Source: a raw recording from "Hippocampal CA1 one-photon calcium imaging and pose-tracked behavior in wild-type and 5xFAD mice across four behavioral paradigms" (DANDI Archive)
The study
The authors imaged dorsal hippocampal CA1 through a GRIN lens with a head-mounted miniscope in freely moving mice, in three kinds of open field and a contextual fear task (chamber pre-exposure, footshock and memory test a week apart). The collection serves to ask how CA1 cells represent place, movement, objects and context across days, genotypes and treatments.

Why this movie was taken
It is one recording of many, not chosen for what it shows. Wild-type female F28, 11 months old, is in the chamber for the first time, before any shock or injection in this task. GCaMP6s brightens as calcium rises in active neurons. Left: fluorescence. Right: local dF/F above each pixel's 30th percentile, diffuse background removed (black 0, white +74.7%), so field-wide changes show only on the left. The clip lasts 59.43 s, starting 75 s into a 5-min session; 178 frames, about 0.34 s apart, each averaging 10 raw frames, so faster changes are blurred. Pixels 2.5 µm. Rigid motion correction was applied; no bleaching correction is stated. The animal is not visible; its motion was scored from a separate video. The view may be rotated or mirrored.

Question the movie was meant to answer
Which CA1 cells are active during first exploration of the chamber, when, and does activity relate to the mouse's movement?

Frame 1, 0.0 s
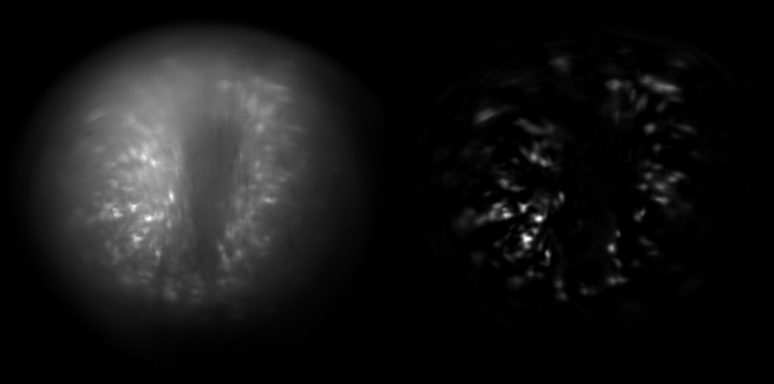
The pyramidal cells of dorsal CA1 lie in a thin sheet beneath the lens, integrating input from CA3 and entorhinal cortex while local interneurons hold most of them quiet. In other work a subset of these neurons fires at particular places, and in mice exploring a new track about a quarter of place fields appeared within the first minute [PMC8775446]. Running need not raise the overall rate: with voltage imaging during novel exploration, most CA1 pyramidal cells fired more during immobility than locomotion [PMC12517686]. When a cell fires, calcium enters through voltage-gated channels and GCaMP6s brightens. The signal outlasts the spikes by a second or more, so each frame carries recent history. The CAG promoter does not restrict the sensor to pyramidal cells, so some foci could be interneurons. This recording asks which cells this unshocked wild-type mouse recruits during her first visit to the chamber, and whether they follow her movement.

At this moment she is moving vigorously (body motion index 640 over the first 2 s) and many neurons already carry raised calcium. Dozens of compact or elongated foci, probably somata with some proximal dendrite, stand above their own baselines on both flanks of a dark, streaked band. The strongest cluster lies on one flank, while other foci are dim, so the activity is uneven rather than uniform. The band itself carries little signal in this frame; it is probably a vessel or fibres obscuring the cells, not a silenced population. A single frame cannot separate a population burst from ordinary ongoing firing, and bleaching could lift early values.

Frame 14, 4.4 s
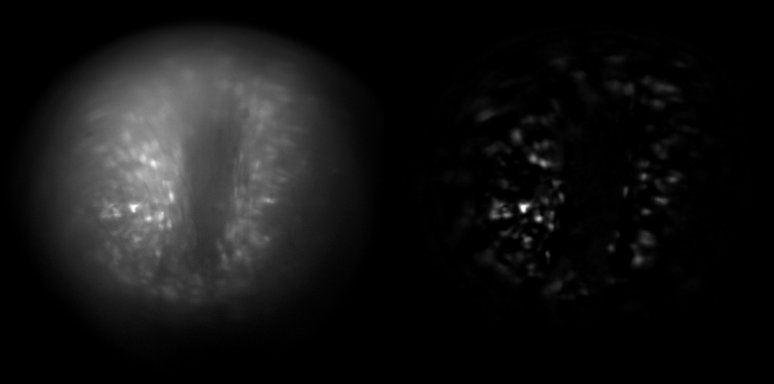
The CA1 population is turning over: many cells active at the start are clearing calcium while a few others begin to fire. In the strongest cluster, one of the brightest neurons fades over about four seconds, yet a close neighbour brightens and stays high, probably because it keeps spiking. Cells at the far end of the opposite flank also dim. Meanwhile, a small elongated cell beside the dark band lights up by 1.3 s, peaks near 2.0 s and then decays, as expected for one short burst read out through slow GCaMP6s. A broader, softer focus lower on that flank builds from about 2 s, probably from out-of-focus or overlapping cells, and another appears on the strong-cluster side by 3.7 s.

These staggered onsets argue against one shared burst over this interval. Fading within seconds beside brightening neighbours also favours calcium dynamics over bleaching. Place-tuned firing as the mouse moves could produce such a handover, but without her track this remains a guess.

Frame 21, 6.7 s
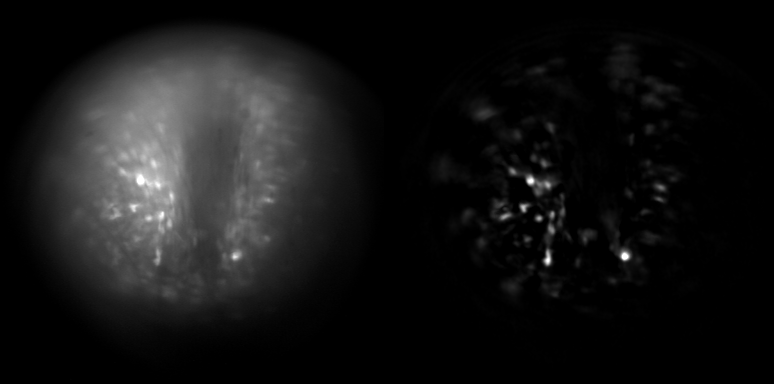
A new group of CA1 neurons is now recruited on both flanks within about a second, while the earlier leaders clear calcium. On the flank opposite the strong cluster, one compact cell beside the band rises steeply from about 6.0 s to become one of the brightest. Over the same period a cell in the upper part of the strong cluster lights up with immediate neighbours, and a row of cells bordering the band strengthens from about 5.4 s. The diffuse glow climbs about 5% with them. The cell that stayed high earlier weakens, and the broad, soft focus across the band fades.

The near-coincident onsets suggest shared input to a subset, perhaps cells with overlapping place fields or a brief network burst; 0.34 s frames cannot tell these apart. Most other cells do not join, so this is not a population-wide event. Her body motion is strong at 4–6 s (index 657) and lower at 6–8 s (405), so faster movement does not obviously trigger the group.

Foci also appear within the band's lower part, brightest around 5.4–6.0 s and then dimming; some active cells or processes probably lie there, partly obscured.

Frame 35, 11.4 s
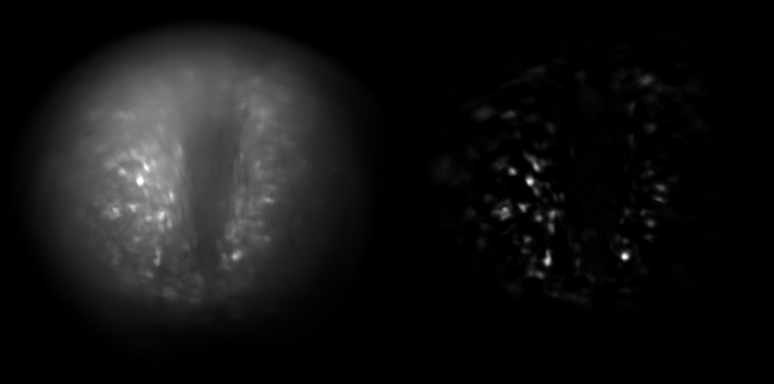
CA1 activity passes to a second set of neurons while the group recruited near 6 s slowly clears calcium. The leaders decay at different rates. In the strong cluster, small neighbours beside the brightest cell peak near 7.4 s and largely fade by about 9 s, as after a short burst. That cell, the compact one across the band and the elongated one low on the cluster's flank stay raised past 10 s and are only weakening by 11.4 s. Such persistence probably reflects continued spiking or a larger calcium load, though display saturation may hide their true peaks.

Meanwhile, small cells bordering the band on the opposite flank brighten between about 7.4 and 9.1 s. Two foci within the lower band appear near 8.4 s and dim again, supporting partly obscured active cells there. By 9.1 s an elongated cell lights up beside the brightest neuron and outlasts them.

This staggered recruitment suits successive place-field crossings, but changing movement or internally generated sequences could also produce it.

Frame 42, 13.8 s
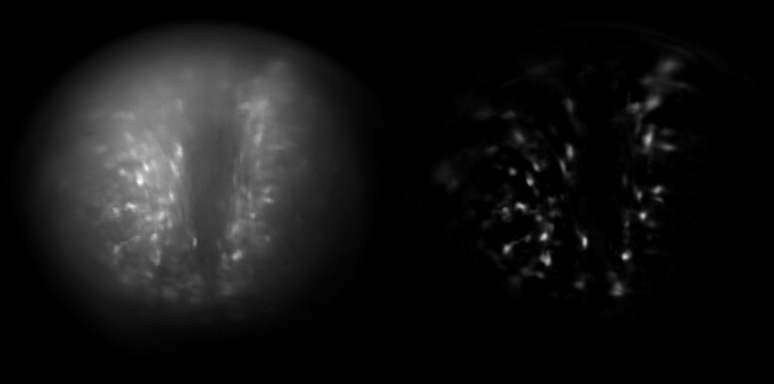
CA1 shifts from a lull into a new wave of recruitment, the broadest since about 6 s. Until 12.1 s the earlier leaders mostly lose calcium and few cells start. By 12.8 s a cell at the band's lower edge lights up with a thin process trailing from it, as do foci at the band's foot and soft ones at the far end of the opposite flank. Elongated cells along both band edges and more cells down that opposite flank follow at 13.4–13.8 s. In the lower strong cluster, a thin process and the bright foci along it rise together, probably a soma and its dendrite, perhaps an interneuron's.

The onsets spread over more than a second, so successive recruitment fits better than one synchronous burst. Older cells hold position as they fade, making a focus shift less likely. Her body motion falls rather than rises here (index 490 at 10–12 s, 290 at 12–14 s), so a burst of running is an unlikely trigger; a change of location or an internally generated sequence remains possible. The compact cell across the band stays bright, probably through continued spiking.

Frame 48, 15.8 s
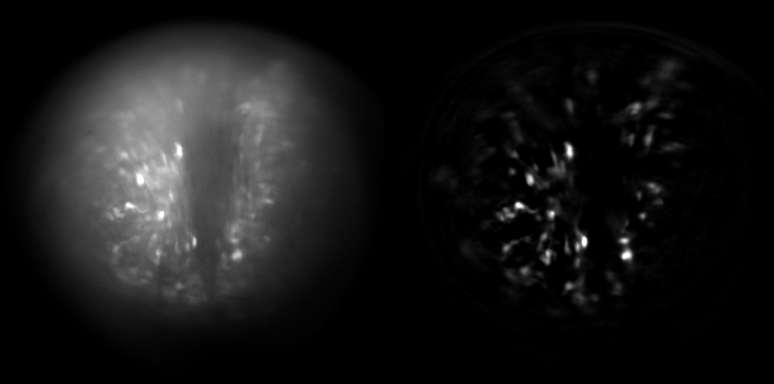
CA1 recruitment turns from a trickle into a nearly synchronous wave across both flanks. By 14.4–14.8 s, two neurons on the strong-cluster side rise sharply: an elongated cell at the band's upper edge, and a mid-cluster cell with a short curved process. Both are still bright at 15.8 s, probably through sustained spiking. Then, between 15.1 and 15.8 s, many more cells join and the diffuse glow jumps about 8%. The cell with the trailing process surges, slender neighbours appear beside it, and across the band the compact cell rebrightens with a cell just next to it. Another mid-cluster cell follows by 15.8 s, and the brightest neuron of the 6 s group starts to climb again.

The rebrightening suggests the compact and trailing-process cells fired new bursts rather than just holding calcium. Cells hold their positions through the jump, so tissue shift does not explain it. Onsets this clustered point to shared drive that includes neuropil or out-of-focus cells. Her body motion is modest (index 311 at 14–16 s), so the wave does not start with vigorous running. Meanwhile, cells at the far end of the opposite flank dim, and the thin process low in the cluster fades along with its bright foci, consistent with one neuron.

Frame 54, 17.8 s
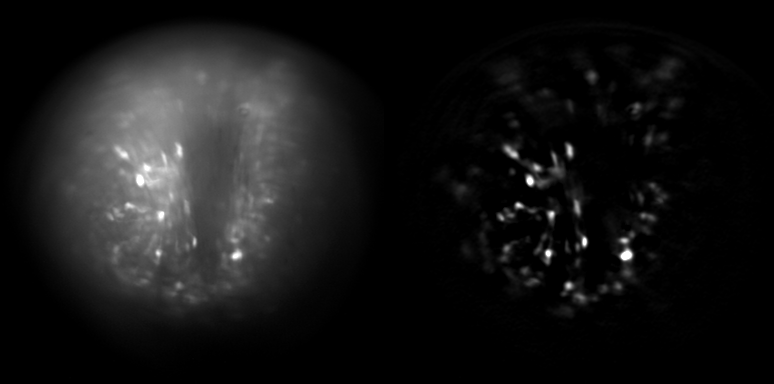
The wave has become a plateau while the mouse is almost still: her body motion index drops to 95 at 16–18 s, the lowest so far, as CA1 neurons recruited around 15 s hold their calcium. Across the band, the compact cell climbs further by 16.5 s and stays at the display ceiling, so it probably keeps firing, while its smaller neighbour fades. On the strong-cluster side, the brightest neuron of the 6 s group refires to near its earlier peak by 16.5 s. An elongated neuron at the upper outer edge, with a thin process running inward, rises from 16.1 to 16.5 s along with a lower mid-cluster cell. All then persist.

Few cells start from 16.8 to 17.5 s, and the diffuse glow begins to ease, probably because continued spiking and slow GCaMP6s decay sustain the cells while shared drive fades. Then a slender focus on the band's edge, faint at 17.5 s, brightens sharply by 17.8 s in line with the trailing process. It brightens as that process's bright soma stays steady or weakens, favouring a separate neuron, though local dendritic calcium is possible. Cells at the far end of the opposite flank keep dimming, so drive remains selective. High activity in a nearly motionless animal argues that running speed is not what sustains this wave; firing at one place while she pauses would fit.

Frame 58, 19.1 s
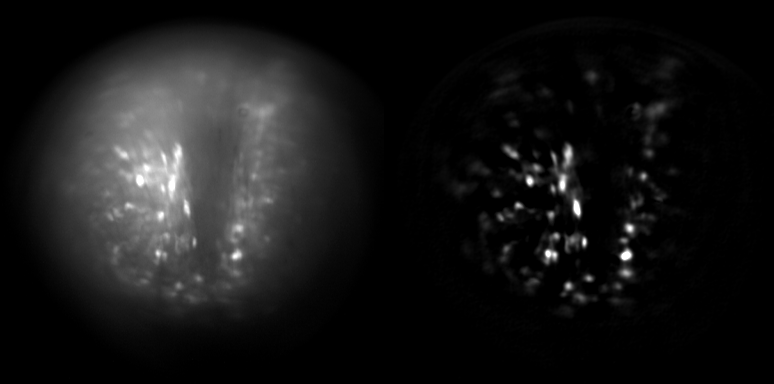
CA1 hands activity to another subset in two stages. First, the slender focus at the band's edge climbs to the display ceiling by 18.5 s and stays there, while the soma with the trailing process slightly weakens. This strengthens the case that it is a separate neuron, probably firing a sustained burst.

Then, from 18.5 to 19.1 s, recruitment spreads to both flanks. A cell at the band's edge just above that neuron lights up steeply, small cells join beside the bright soma low in the cluster, and faint arched processes or overlapping cells appear next to the trailing-process cell. Across the band, a new cell rises just above the compact one and its neighbour, and soft foci strengthen farther up that flank.

Meanwhile, the outer elongated neuron and the mid-cluster cell lose calcium; the latter's curved process fades more than its soma, as expected if thin processes clear calcium faster. The clustered onsets suggest shared drive to a new subset. She is still moving little (index 152 at 18–20 s), so running into a new place is an unlikely cause; a small turn, a change of attention or internally generated activity remains possible.

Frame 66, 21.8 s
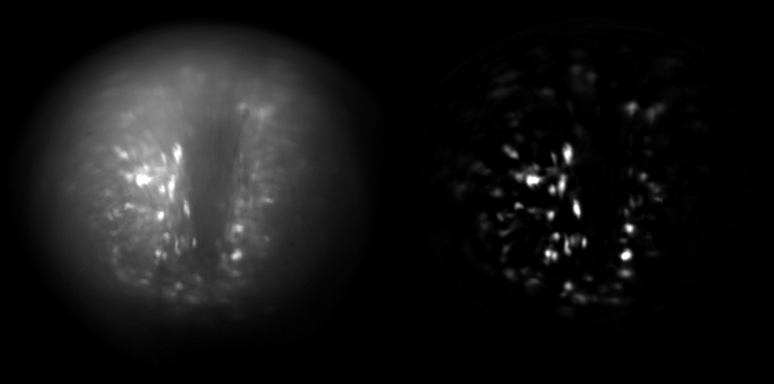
CA1 recruitment climaxes in a single step and then drains away. Between 19.1 and 19.5 s the diffuse glow jumps by almost 7% and active cells on both flanks brighten together, bringing more of the population above baseline than at any earlier moment. The elongated band-edge neuron that led near 15 s returns to the display ceiling beside the newer band-edge cell, and soft foci flare along the upper opposite flank. From then on glow and cells fall steadily to 21.8 s, too fast for bleaching.

There is one strong exception. Between 19.1 and 20.1 s, a bright mid-cluster neuron broadens into a patch with thin processes reaching toward the band, and it remains bright at 21.8 s. Either this cell fires again and reloads its dendrite, or an adjoining neuron joins it; the overlap prevents a firm choice. A small cell between it and the band also brightens by about 20.1 s, then weakens, as after a shorter burst. A compact focus at the far end of the opposite flank emerges by 21.5 s, so recruitment has not stopped.

She moves little at the peak (index 152 at 18–20 s) and somewhat more as activity falls (250 at 20–22 s), so slowing does not explain the decline. A brief synchronous input during a pause is plausible, but needs electrical recording to identify.

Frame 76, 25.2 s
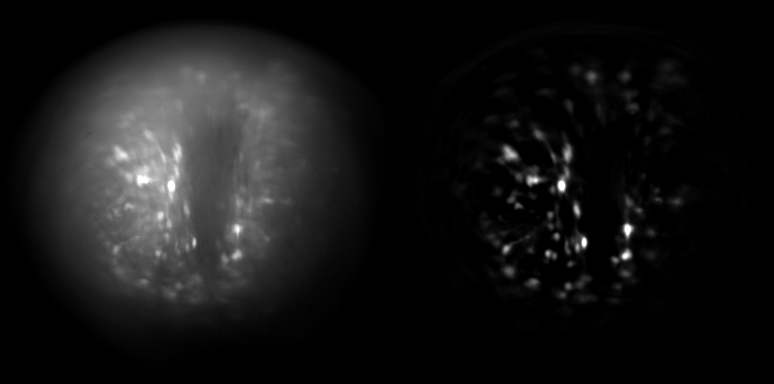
CA1 coasts through a lull, then abruptly recruits a group on both flanks, several of them neurons that had led before. Until about 24.2 s most recent leaders lose calcium, including the mid-cluster patch and the slender band-edge neuron. The exceptions are the outer elongated neuron and the band-edge cell recruited at 19 s, which rebrighten by 23.5 s, probably by firing again on their own.

The first sign of wider change comes at 24.5 s across the band, where the cell above the compact one and a small neighbour brighten. By 25.2 s that upper cell, the trailing-process cell and the band-edge cell on the strong-cluster side are at or near the display ceiling, while the diffuse glow rises about 4%, suggesting a broader drive that includes neuropil. All three had fired between 15 and 20 s, so this is largely a return of earlier members mixed with new, dimmer cells. Thin processes also appear, among them a long one low in the cluster, probably the same one seen near 13.8 s. Spikes carrying calcium into dendrites could explain them, although a slight focus shift might add to their sharpness. The mid-cluster patch and compact cell do not join, so recruitment stays selective. Her body motion is moderate throughout (416 at 22–24 s, 360 at 24–26 s), so no surge of movement accompanies the onset.

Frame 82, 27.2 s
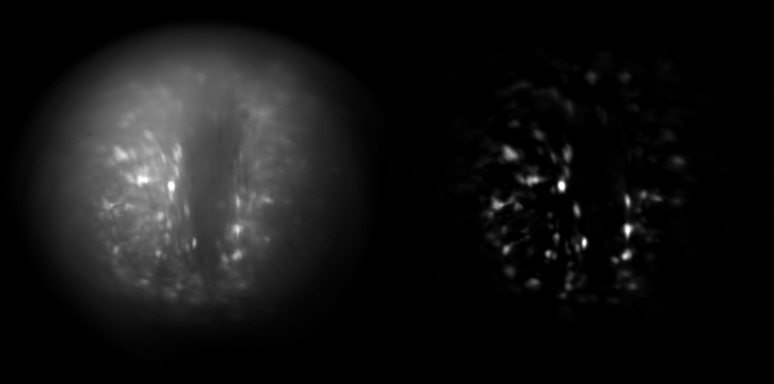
CA1's abrupt recruitment at 25 s gives way to a smaller, local handover as shared drive probably eases. The diffuse glow falls, and soft foci at the far ends of both flanks and small cells in the lower strong cluster lose calcium. The long thin process low in that cluster fades more than its bright end, which is probably the soma, as expected if calcium clears faster from thin processes.

New activity starts in two places. Across the band, a slender neuron just above the brightest cell on that flank lights up by 26.2 s, strengthens by 26.5 s and then holds, while foci reaching outward beside it also brighten. At the strong cluster's outer edge, a branched focus emerges at 26.5 s and grows through 27.2 s, either a soma with dendrites or overlapping cells. These rises oppose the falling glow, so they reflect selective firing rather than a field-wide change. The two brightest band-edge neurons stay near the display ceiling, probably still spiking.

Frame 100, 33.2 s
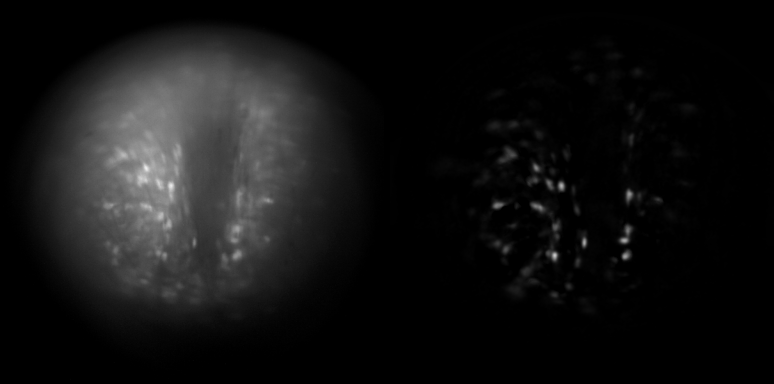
CA1 sinks into a lull of about three seconds, then starts a staggered recruitment that builds on both flanks through 33.2 s. Until 30.2 s the leaders from the 25 s burst, including the band-edge neurons and the mid-cluster patch, slowly lose calcium where they were. The brightest of them takes several seconds to fade, longer than I would expect after a single short burst, so its spiking probably tapers rather than stops. This lull falls while she moves more (index 518 at 28–30 s), so stronger movement does not raise activity here.

A soft, elongated focus low in the cluster appears first, by 30.2 s. By 31.2 s a focus about 10–20 µm up the band edge from the slender neuron across the band lights up while that neuron keeps fading, so this is probably an adjoining cell or its process rather than the same neuron firing again. Foci farther up that band edge and a column of small cells opposite also emerge. An elongated mid-cluster neuron strengthens by 32.2 s. By 33.2 s a new cell lights up beside the old band-edge leader. One low in the cluster and one beneath the bright cell across the band rise again, both having been active between 15 and 20 s.

The diffuse glow barely changes. This gradual turnover contrasts with the abrupt 25 s onset and suits successive place-tuned firing, though without her track internally driven sequences remain possible.

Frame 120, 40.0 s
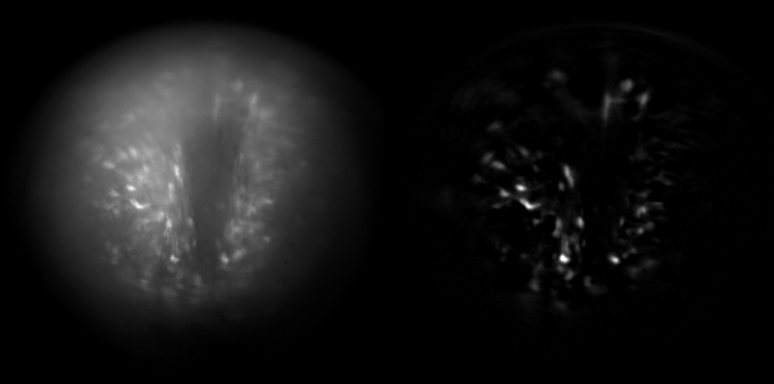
CA1 passes through a lull in which one neuron fires strongly almost alone, then recruits a new group on both flanks. As the 33 s group loses calcium, a cell low in the strong cluster lights up beside its fading neighbour by 35.6 s and reaches the display ceiling by about 37 s. A straight process rises with it and opens into a soft plume, probably a dendrite and its out-of-focus branches. From 36.9 to 38.6 s the process loses about 40% of its contrast while the soma loses less than 10%, as expected if the thinner process clears calcium faster; it then partly recovers by 39.3 s.

This soma fires while the mouse moves harder than at any earlier time (index 858 at 36–38 s) and the rest of the population is near its quietest. It may prefer a behaviour or place she is passing through, but one coincidence cannot show tuning.

From 38.3 to 38.9 s, as her motion falls back (394 at 38–40 s), two mid-cluster neurons, one with a curved process, brighten with an elongated cell at the band's edge and a compact cell across the band. They resemble the pair active near 15 s but are probably other neurons: the elongated cell sits about 50 µm farther down the band edge. Foci and a linear structure also appear at the far end of the opposite flank, where slight tissue movement may contribute.

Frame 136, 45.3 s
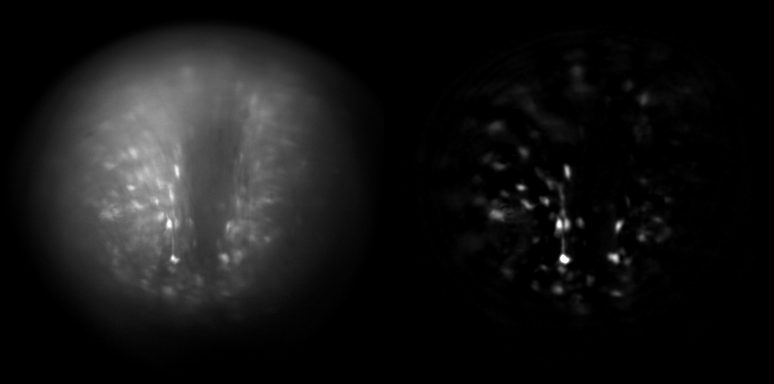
CA1 completes its recruitment on both flanks, then narrows to a few leaders while one neuron reactivates and a second joins beside its process. By 41.0 s, a neuron at the strong cluster's band edge rises steeply as the compact cell that appeared at 38 s and one above it brighten across the band. The elongated band-edge cell and a soft focus at the band's foot follow by 41.6 s. The leaders then fade over seconds, probably through tapering spiking, while the far-end foci and linear structure fade gradually, which fits calcium clearance better than a brief movement artefact.

From 43.6 s, the low soma that led the earlier lull climbs back to the display ceiling and its straight process sharpens, peaking near 44.0–44.7 s. At 45.0–45.3 s a second focus lights up beside the band-edge neuron, and a line above it running up to branches brightens in the same frames. By then the low soma and its straight process are already weakening, so the lower part of this upper line probably belongs to the new focus, although in projection it makes one continuous thread with the low soma's process. The finer branches farther up may come from yet another cell.

In that last frame the diffuse glow also jumps by about 5% and a soft, streaked patch appears in the outer cluster, the start of a broader drive. Her body motion is moderate (472 at 42–44 s, 336 at 44–46 s).

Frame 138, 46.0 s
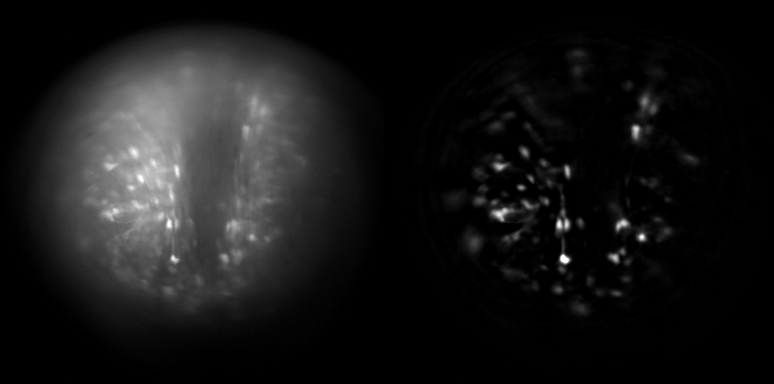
CA1 abruptly recruits a new group on both flanks in under a second, and the diffuse glow climbs a further 6%, so the drive reaches neuropil or out-of-focus cells too. Across the band, a neuron at the upper band edge goes from near baseline at 45.3 s to bright at 46.0 s, and a soft focus above it rises too. A faint line running down the band edge from it may be its process. Lower on that flank, a small cell set back from the band rises steeply, and a focus joins the slender neuron there; it climbs while the slender one slowly fades, so it is a second cell.

In the strong cluster, the outer streaked patch and an upper outer cell brighten with small neighbours. The low soma and band-edge pair stay equally sharp and in place, so selective firing explains the patch's growth better than my earlier caution about tissue motion, though local movement could contribute to the streaks. The line just above the pair peaks with the newer of the two cells at 45.7 s while the low soma slowly declines, which supports it being that cell's process. The finest branches farther up are already fading, as thin dendrites would if they clear first. Near-simultaneous onsets suggest shared drive; her body motion is only moderate (336 at 44–46 s), so a surge of movement is not the trigger.

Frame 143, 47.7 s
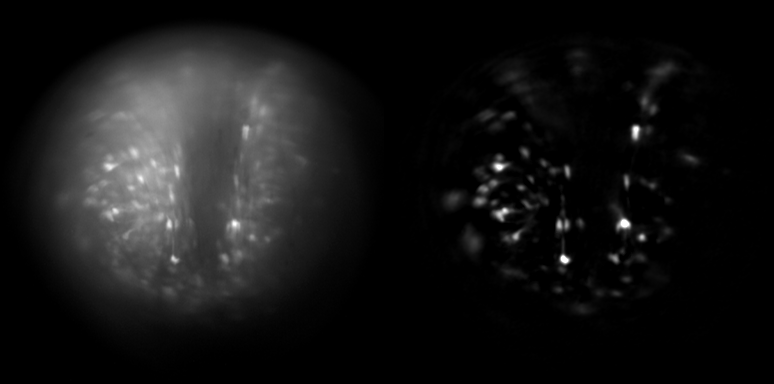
CA1 recruitment concentrates on the flank opposite the strong cluster, and the wave peaks while the mouse moves little (index 178 at 46–48 s). The upper band-edge neuron and the cell that joined beside the slender neuron both climb to the display ceiling by about 46.3–46.7 s; the joiner stays there and the upper one only eases, probably through continued spiking. The slender neuron itself does not rise but slowly loses calcium. Between the two leaders, an elongated focus, barely visible at 46.0 s, lights up by 46.3 s, strengthens by 46.7 s and persists. It lies along the faint line I tentatively gave to the upper neuron, so part of that line may instead belong to this cell, or to the lower neuron's dendrite.

A soft streak also builds toward the far end of this flank by 46.7 s, probably out-of-focus cells or processes. In the strong cluster, the upper outer cell keeps brightening and a cell with a process lower down strengthens, while the band-edge pair weakens and the streaked outer patch, after peaking near 46.5 s, begins to fade. The diffuse glow falls about 6% from 46.0 s although the leaders stay bright, so shared drive is already easing while selected cells carry on.

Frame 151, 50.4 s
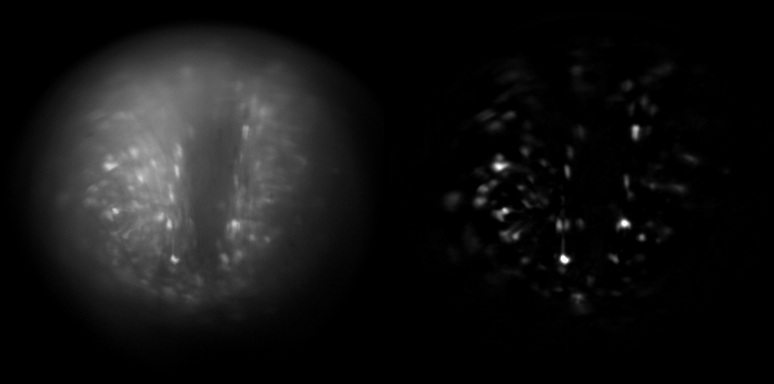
CA1 slides into a lull as the 46 s group clears calcium, with a few faint recruits starting near its end. Across the band, the upper band-edge neuron loses calcium gradually over more than two seconds, and the soft streak beyond it fades, leaving small separate foci. The lower leader beside the slender neuron weakens far less, probably because its spiking tapers more slowly; the slender neuron has lost over a third of its signal. In the strong cluster, the outer soft patches and many small cells dim, while the upper outer cell stays bright. The low soma looks steady near the display ceiling, but its fluorescence drifts down until about 49.7 s while the contrast of its straight process falls by roughly a third, so it probably fires little. A small rise at 50.4 s hints at renewed firing.

The diffuse glow drops about 6% by 49.0 s and then flattens, far too fast for bleaching, so shared drive has fallen. It falls as the mouse moves more (index 423 at 48–50 s, against 178 in the previous 2 s), so slowing does not explain it. Against this decline, the elongated focus across the band extends downward by 49.4 s. By 50.0 s a faint streak appears outward from it, and a soft focus emerges at the band's foot. Both persist at 50.4 s, probably dim processes or out-of-focus cells, although slight tissue movement could contribute.

